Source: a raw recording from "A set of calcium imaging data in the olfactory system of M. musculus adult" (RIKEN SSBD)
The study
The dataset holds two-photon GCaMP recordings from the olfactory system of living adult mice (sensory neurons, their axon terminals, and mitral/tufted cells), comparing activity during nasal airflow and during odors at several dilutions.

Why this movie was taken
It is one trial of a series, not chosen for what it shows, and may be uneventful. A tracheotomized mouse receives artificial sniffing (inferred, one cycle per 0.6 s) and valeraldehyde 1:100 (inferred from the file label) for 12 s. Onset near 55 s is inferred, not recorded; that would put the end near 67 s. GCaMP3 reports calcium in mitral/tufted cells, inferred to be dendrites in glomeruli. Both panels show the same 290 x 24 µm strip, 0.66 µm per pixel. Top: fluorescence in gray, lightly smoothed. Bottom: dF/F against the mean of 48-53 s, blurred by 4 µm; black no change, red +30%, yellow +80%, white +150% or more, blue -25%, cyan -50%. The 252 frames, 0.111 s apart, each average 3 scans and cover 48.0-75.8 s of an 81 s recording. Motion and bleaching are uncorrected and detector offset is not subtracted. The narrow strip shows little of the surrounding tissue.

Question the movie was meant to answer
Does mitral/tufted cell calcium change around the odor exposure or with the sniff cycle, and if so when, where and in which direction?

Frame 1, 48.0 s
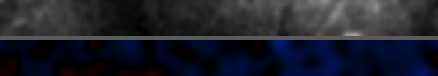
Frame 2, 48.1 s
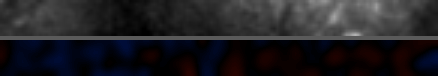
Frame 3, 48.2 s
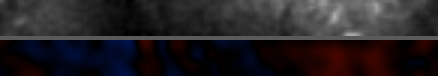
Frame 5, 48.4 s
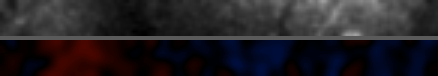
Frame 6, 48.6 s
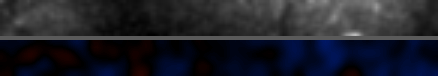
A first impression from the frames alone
The post-odor deficit appears deepest where the airflow rhythm was strongest, not where the late odor response was strongest. Seen: before odor, crests at 48.2 and 51.9 s and troughs at 48.6, 50.3 and 53.3 s are strongest around the oblique streaks. After odor the deficit at 67.8-74.9 s is deepest in nearly the same place. The strongest late odor response is elsewhere, at the outer edge, which shows no deficit. Inference: the undershoot may be loss of the calcium that airflow normally sustains, not an inhibition proportional to the odor response. That would link it to the shrunken airflow rhythm. Rival: streaks are the sharpest structures, so focus change would also act most strongly there, both rhythmically and slowly.

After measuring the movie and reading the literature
Post-odor calcium dip follows the airflow rhythm map
In four of four repeat trials from one spot in one mouse, calcium in a cluster of olfactory bulb dendrites fell lowest after a 12-second odor where it had pulsed most with airflow before it, not where the late average odor response was largest; the cause is untested.

The strip crosses a strongly responding glomerulus on the right and a weaker one on the left. Everything below comes from one field, one mouse, one odor and four repeat trials.

Two things limit the claim. The causal tests (sensory-axon imaging, airflow stopped without odor, a reference dye) cannot be run here. And one requested control came out against it: over the whole right glomerulus, after brightness, gradients and curvature are removed, the dip and the pre-odor rhythm correlate only 0.28-0.38, no better than shifted maps in 0 of 4 trials. They beat shifted maps in 4 of 4 only when the late odor response is modelled too or the outer edge is left out, an after-the-fact choice and marginal in trial 27.

What is seen is nevertheless consistent. The right glomerulus pulses at 1.67 Hz before odor in 4 of 4 trials, and the named crests and troughs are real, about 5%. The deepest tenth of the dip overlaps the strongest tenth of the rhythm by 80-88% and the late odor maximum by 0%, in 4 of 4, using rhythm from other trials. The edge stays above baseline. The odor-evoked rhythm also peaks on the streak, so only the late mean response lies elsewhere.

Could processing have made it? The shared baseline cannot, since rhythm came from other trials. The 4 µm blur enlarges patches and leaves few independent ones. Averaging three scans slightly weakens the rhythm. The excerpt ends before full recovery. dF/F with an unsubtracted offset makes dim areas look weaker, which may contribute to the match with brightness. A 0.3-0.5 µm drift and some glomerular blurring are real, but the match survives drift correction and a bright body barely changes.

Mechanism is inferred. In the streak, rhythm almost vanishes and then returns with the mean in 4 of 4 trials, as lost airflow-sustained calcium predicts. Against it: the dip is twice as deep as the normal troughs, and the left glomerulus dips in 4 of 4 although its rhythm clearly shrinks in only 2. The edge offset hardly decays, so its origin is unknown. Inhibition of the same dendrites would give the same right-hand maps.

The nearest paper opened is PMC13066794, which shows inverted post-odor activity across mouse glomeruli; PMC13116878 shows airflow-dependent resting calcium. What may be new is only the match of the two maps inside one glomerulus. The probable source paper, Iwata et al. 2017, was not readable.

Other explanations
1. Inhibition or after-hyperpolarization of the same dendrites (about 30%, inferred). It would silence rhythm and lower calcium together, so these maps cannot separate it from lost input. The left glomerulus dip with little rhythm loss favours it there.

2. Common cause: brighter or more active dendrites show more of everything (about 15%). For: brightness alone correlates 0.75-0.90 with the deficit, and the full-region partial correlation is not above chance (0 of 4). Against: 4 of 4 above the null without the edge, and the bright blob changes only post/pre 0.979-1.005.

3. Focus or drift (under 5%). Against the biological reading: a real post-odor shift of 0.4-0.8 px (0.3-0.5 µm); sharpness in the glomerulus falls, from about 0.070-0.076 to 0.063-0.070; shift plus blur explains 24-35% of the change. Against this rival: the match survives drift correction, sharpness elsewhere is unchanged, and motion by sniff phase is at most 0.2 px. Not absolutely excluded without a reference dye.

4. Bleaching or gain (under 2%): the mean partly recovers and the blob is nearly constant.

5. Inhibition proportional to mean odor response: not supported in the right glomerulus (r about -0.5 with edge, +0.35 without).

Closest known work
Nearest: PMC13066794 (opened at passages), mouse mitral/tufted glomerular dendrites with GCaMP6f. Same: lasting post-odor activity inverted relative to the odor response. Differs: compared across glomeruli; the passages read show no comparison with an airflow-rhythm map inside a glomerulus. Left as new: only that within-glomerulus match, in one glomerulus.

PMC13116878 (opened at passages): resting glomerular calcium falls when a nostril is plugged. Same: airflow sustains baseline. Differs: mixed cells, plugging not odor.

PMC8059884 (opened at passages): suppressed mitral/tufted calcium is nearly always accompanied by reduced glutamate input. Supports lost drive; the responses analysed are mainly during odor.

PMC7378796 (opened at passages): sniff-locked baseline activity of sensory and mitral/tufted cells; no post-odor map seen.

PMC6597857 (opened at passages): some superficial tufted cells respond to clean-air inhalation, and detecting suppression depends on baseline activity; not mapped against an undershoot.

PMC3166066 (opened at passages): rat bulb spontaneous firing and respiratory locking persist under olfactory nerve block. Cautions against assuming a sensory origin.

PMC4585128 (opened): title and abstract attribute habituation after 30 s odor to reduced peripheral input; my terms returned only references.

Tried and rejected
Raw gray-panel dF/F overstates change because a black level is subtracted; decoded colour dF/F was used and the offset recovered (r 0.999). A first colour decoding with wrong anchors was corrected from a check. In the left glomerulus, projecting rhythm on the streak phase gave a false r of -0.86 because it runs about 100 degrees out of phase; own-phase amplitude gives +0.77. It is therefore not a rhythm-free control. Same-trial correlations were replaced by cross-trial ones.

A negative control, the change between the two halves of the pre-odor period, gave partial correlations with rhythm of +0.22, -0.12, -0.60 and +0.20 (trials 26-29, x 288-408). Its maps are much weaker (sd 0.004-0.007 against 0.026-0.035), but -0.60 shows that chance drift can correlate this strongly in so few patches.

